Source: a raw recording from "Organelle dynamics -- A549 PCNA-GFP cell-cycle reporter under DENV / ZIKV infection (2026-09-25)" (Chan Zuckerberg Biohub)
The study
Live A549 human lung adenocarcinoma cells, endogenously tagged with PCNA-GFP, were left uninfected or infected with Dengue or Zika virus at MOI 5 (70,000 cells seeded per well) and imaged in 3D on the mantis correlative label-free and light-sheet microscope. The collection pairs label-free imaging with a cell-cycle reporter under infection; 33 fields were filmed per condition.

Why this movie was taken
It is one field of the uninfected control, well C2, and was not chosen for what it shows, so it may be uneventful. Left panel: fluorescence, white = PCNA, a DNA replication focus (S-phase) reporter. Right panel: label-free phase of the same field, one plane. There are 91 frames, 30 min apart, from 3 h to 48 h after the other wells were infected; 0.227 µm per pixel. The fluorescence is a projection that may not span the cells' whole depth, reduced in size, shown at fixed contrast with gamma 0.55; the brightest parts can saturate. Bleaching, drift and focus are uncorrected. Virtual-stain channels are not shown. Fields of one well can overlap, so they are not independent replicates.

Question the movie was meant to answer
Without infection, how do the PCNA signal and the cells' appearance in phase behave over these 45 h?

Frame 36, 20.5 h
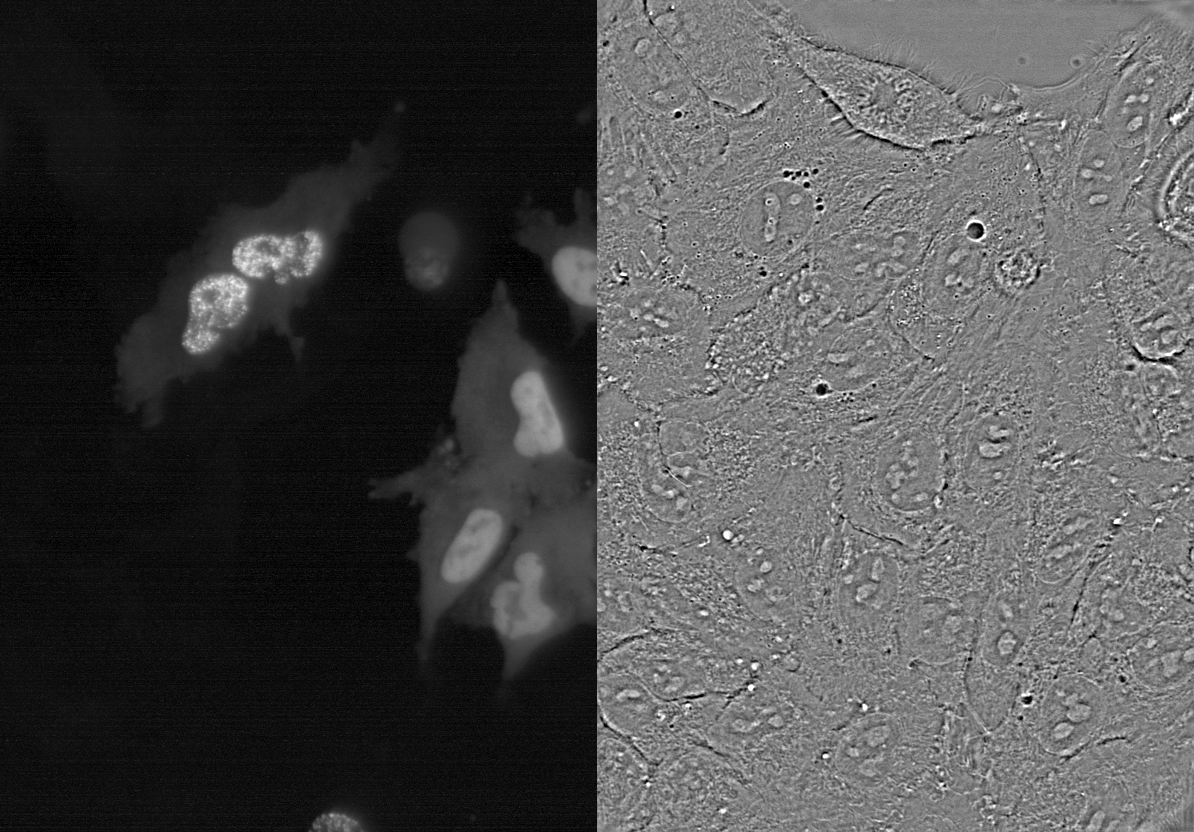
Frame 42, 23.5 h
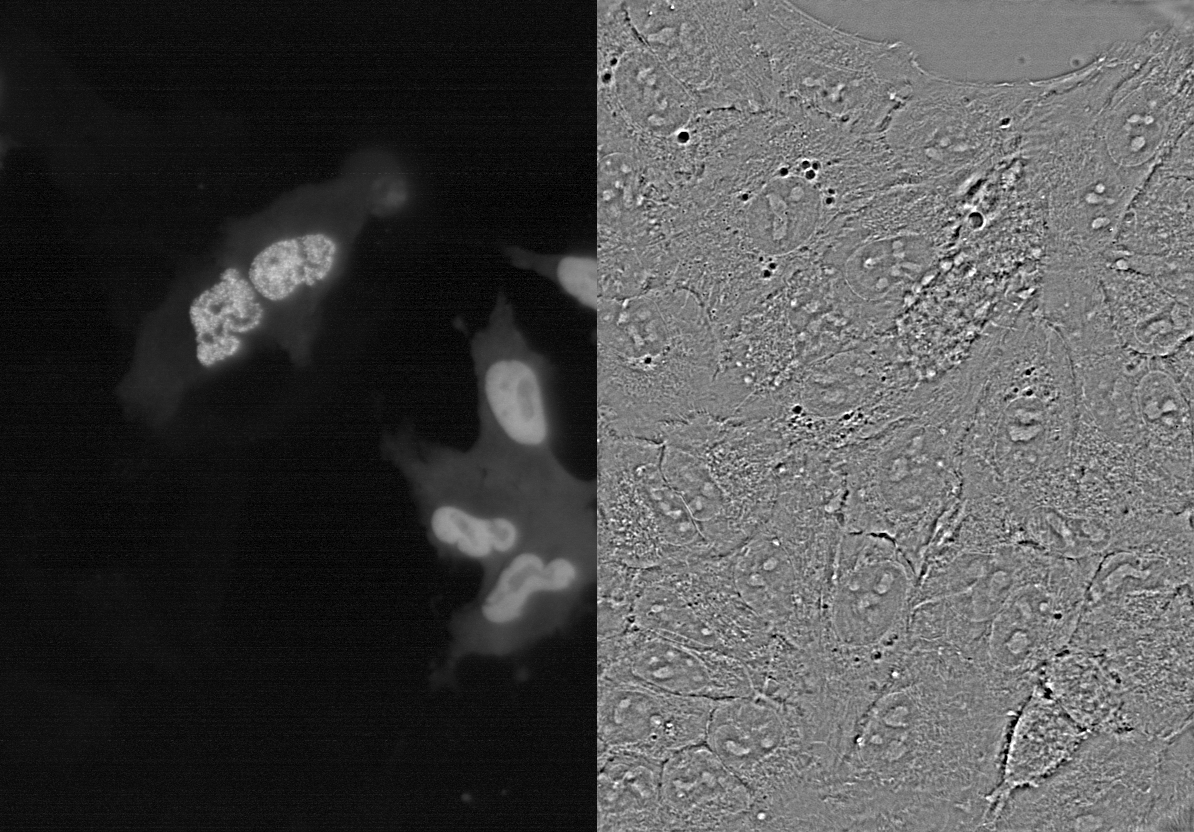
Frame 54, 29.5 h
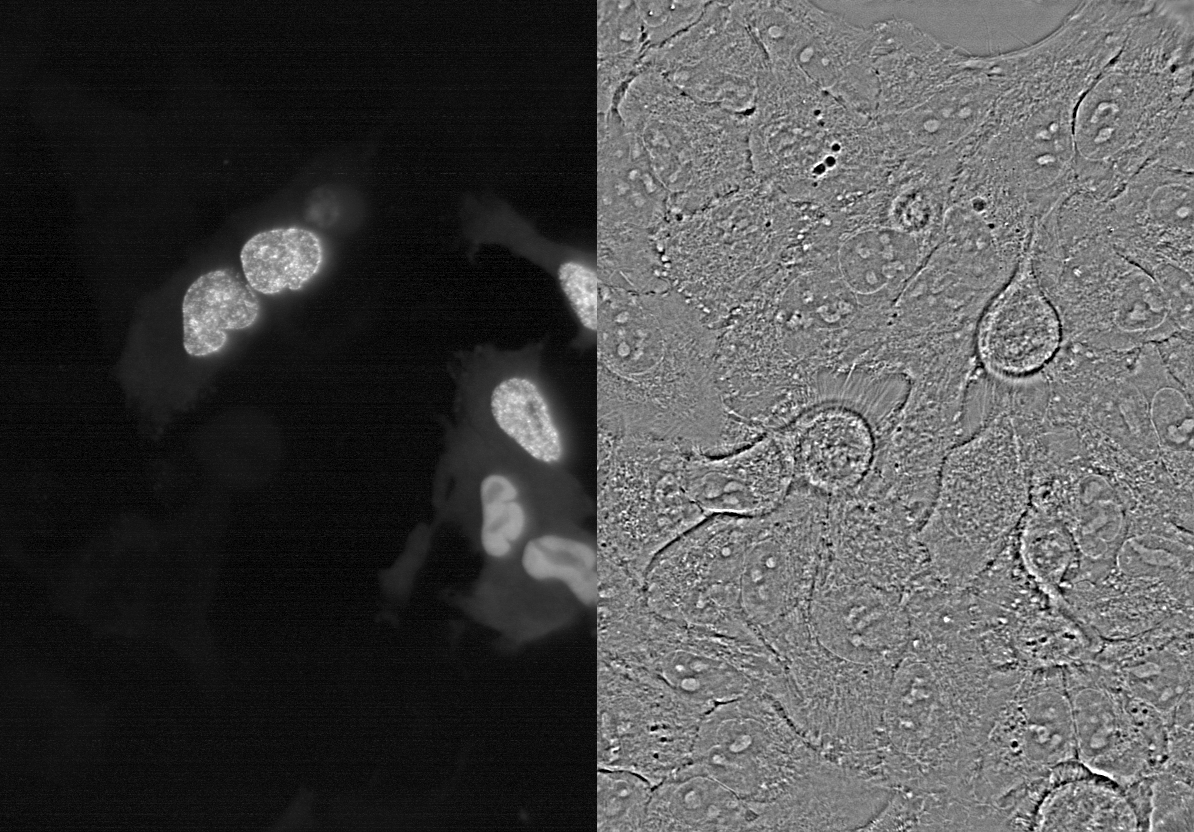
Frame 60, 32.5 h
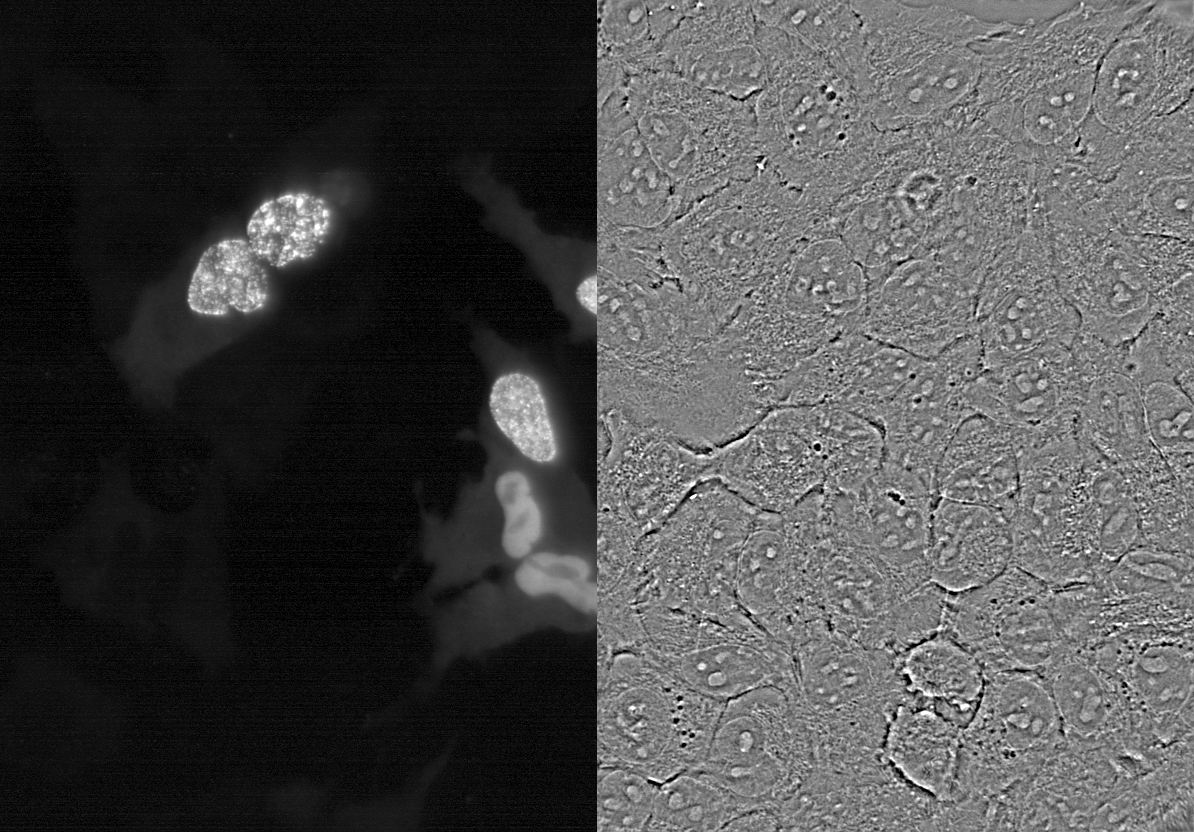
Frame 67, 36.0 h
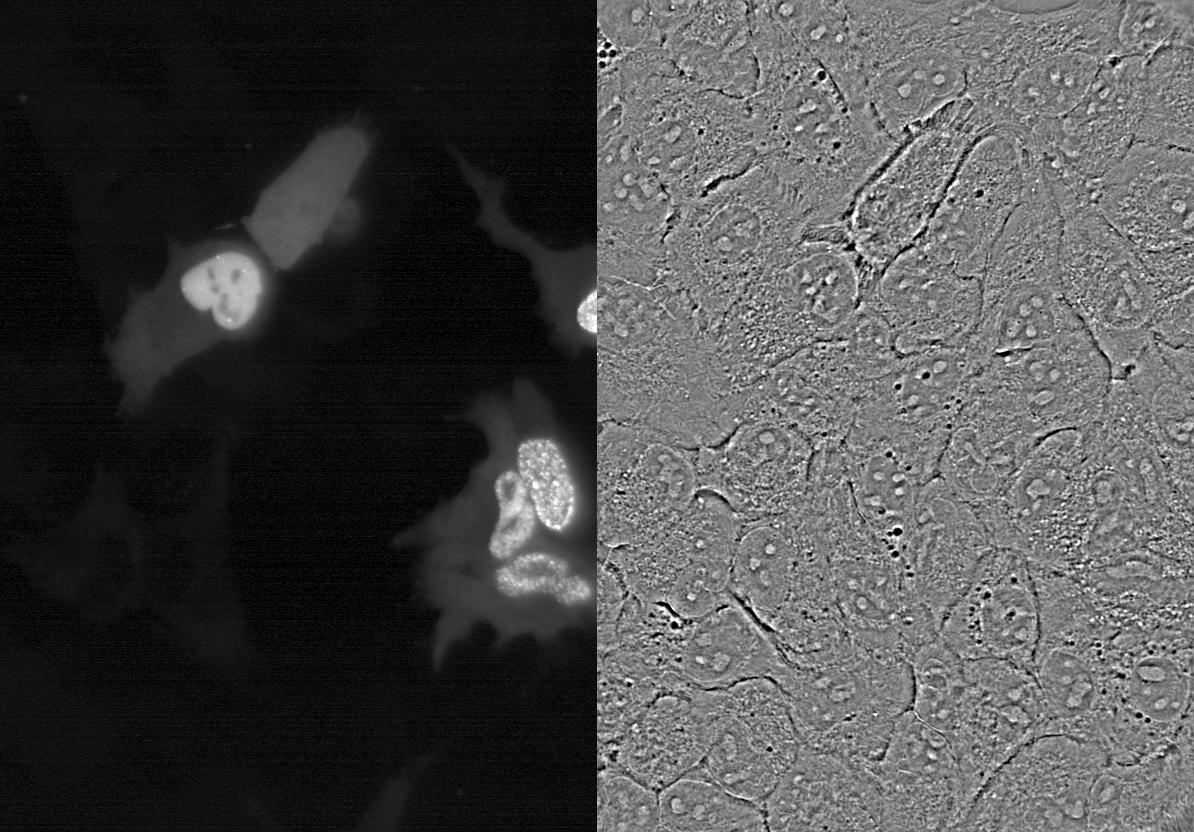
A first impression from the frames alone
A dead cell's remains stay with a dividing neighbour and seem to pass to only one daughter, which keeps a strongly lobed nucleus. The dying round cell dims and swells at 20.5 h. Its faint PCNA-positive remains become a compact granular body beside the upper sister from about 23.5 h. The body is still at the margin of her cell when she enters mitosis at 36.0 h. Comparing the two panels afterwards, the granular body in phase lies close to or over one granddaughter's nucleus from about 41.5 to 48.0 h. That nucleus is the strongly lobed one. By 47.0 h its sister has started S phase and it has not. This suggests a corpse phagosome inherited by one daughter, which may deform her nucleus or delay her S entry. The host herself was not slowed: she finished her cycle before her sister. The body also stays faintly fluorescent for over 12 h, and GFP usually dims in acidic compartments. It may therefore acidify slowly, or may lie on the sheet rather than inside a cell. One pair cannot show causation.

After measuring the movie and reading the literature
Dead cell's remains linger beside dividing cells
The faint remains of one dead cell stay beside a dividing neighbour and later overlie one of her two daughters, but in both images of the mitosis they lie mostly outside her outline, and the daughter's nucleus was lobed before they overlay it; whether they were on the cells or inside one cannot be told from these flat images.

First, the limits: this is one corpse and one division, in a projection with one phase plane. Whether the body is inside a cell, and at what height, cannot be tested here.

The remains are real. A rounded labelled cell blebs at 20.0 h and loses about half its signal, leaving a granular core and a diffuse halo. The core lies beside the upper sister from 23.5 h and is still fluorescent at 38.5 h. She was not slowed; she finished S phase and entered mitosis before her sister.

Her division is the best test of inheritance. PCNA then fills her cytoplasm and draws her outline. In 2 of 2 mitotic frames the body's centre is outside that outline, by 0.9-3.5 µm depending on the contour, with 0-31% of its disc inside. Its free side shows no brighter rim. That argues against a phagosome inside the mother, but a thin bulge of cytoplasm is not excluded, and wide edges occur elsewhere on the cell.

After division the evidence is weaker. At 37.0-38.5 h it looks like a separate ball, but thresholding cannot separate it from the daughters' cytoplasm, and a partial brighter rim at 38.0-38.5 h could mean uptake. It then overlies the lower daughter's nucleus (40.0-41.0 h), lies 2.4-4.5 µm off it (41.5-43.5 h), and overlies it again in all 8 marked frames from 44.0 h. Debris pushed about on the cells fits best; uptake by a daughter remains possible, and projection alone could give the overlap.

The nuclear effect has the wrong order: the lobe is present at 37.5-38.0 h, with the body 7-8 µm away (1 of 1 nucleus). An influence during nuclear re-formation is not excluded. In another uninfected field, both daughters of one division became strongly lobed with no corpse seen.

The S-phase delay is a lower bound of 1.5-2 h, cut off by the end of the movie. Two clear pairs elsewhere differ by about 3 h without a corpse seen; against that, the first upper pair here differed by only 0.5-1 h. Both lower cousins, born later, are also not in S at 48 h. Sister G1 lengths correlate only moderately in RPE1 cells.

The nearest paper opened reports engulfed cells disturbing host division, and no evident entosis in A549. Epithelial corpses and their uptake are known. The record has no paper. Nothing new is demonstrated; the 3D stacks at 36-40 h would decide.

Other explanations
1) Taken up by one daughter at or after division (from 37 h on), about 13%. FOR: poor separation in frames 69-72, partial rim, lasting overlap from 44 h. AGAINST: moves off and on the nucleus; no membrane visible.
2) Inside an unlabelled neighbour, about 12%. FOR: outside labelled cytoplasm at mitosis, unlabelled cells all round. AGAINST: later crosses the labelled nucleus.
3) Inside the mother and inherited (first reader), about 10%. FOR: overlaps her cytoplasm before mitosis, stays with her family. AGAINST: outside most of her outline in 2 of 2 mitotic frames. A thin bulge around the body cannot be ruled out in projection.
4) The corpse deformed the nucleus or delayed S, about 5%. AGAINST: lobe present before overlap (1 of 1), larger gaps without a corpse seen (2 of 2 pairs), lobed pair without a corpse seen. FOR: it is the lobed, later daughter that the body overlies; n = 1.
5) Slow acidification: untestable; an external corpse keeps GFP without it.

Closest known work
Nearest: PMC6076230 (opened): engulfed cells interfere with host division, with failed division, multinucleation and tripolar mitosis. Differs: inner cell enclosed, p53-mutant or null lines; here one bipolar division with the body mostly outside. It reports no evident entotic engulfment in A549.
PMC5505699 (opened): mitosis-driven entosis in adherent cells, hosts more often multinucleate. Differs: a living mitotic cell goes in; here the cell was already dying or dead.
PMC5158079 (opened): extruded apoptotic cells sit on epithelial sheets and neighbours can engulf them (MDCK). Same: corpse on epithelium. Differs: no division followed in the passages read.
PMC7448217 (opened): primary airway epithelial cells engulf apoptotic cells; so uptake is possible.
PMC5364389 (opened): RPE1 sisters' G1 lengths correlate only moderately (R=0.53). Explains the gap without a corpse; different cell line.
Left as new: nothing demonstrated; only a single, undecided case of a corpse staying with a family through a division.

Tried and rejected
My first statement that the body was outside both daughters in frames 69-72 failed the threshold test and is withdrawn. The 'no such shelf elsewhere' statement is withdrawn: other edges are also wide. Automatic solidity across movies (16-32% at or below 0.92) merges touching sisters and is not used as a rate. Upper-daughter solidity after S-phase texture appears is a mask failure. GFP could not follow the body after about frame 74, so phase was used. Acidification was not testable. The Zika movie shows round granular bodies over its sheet, not tracked.

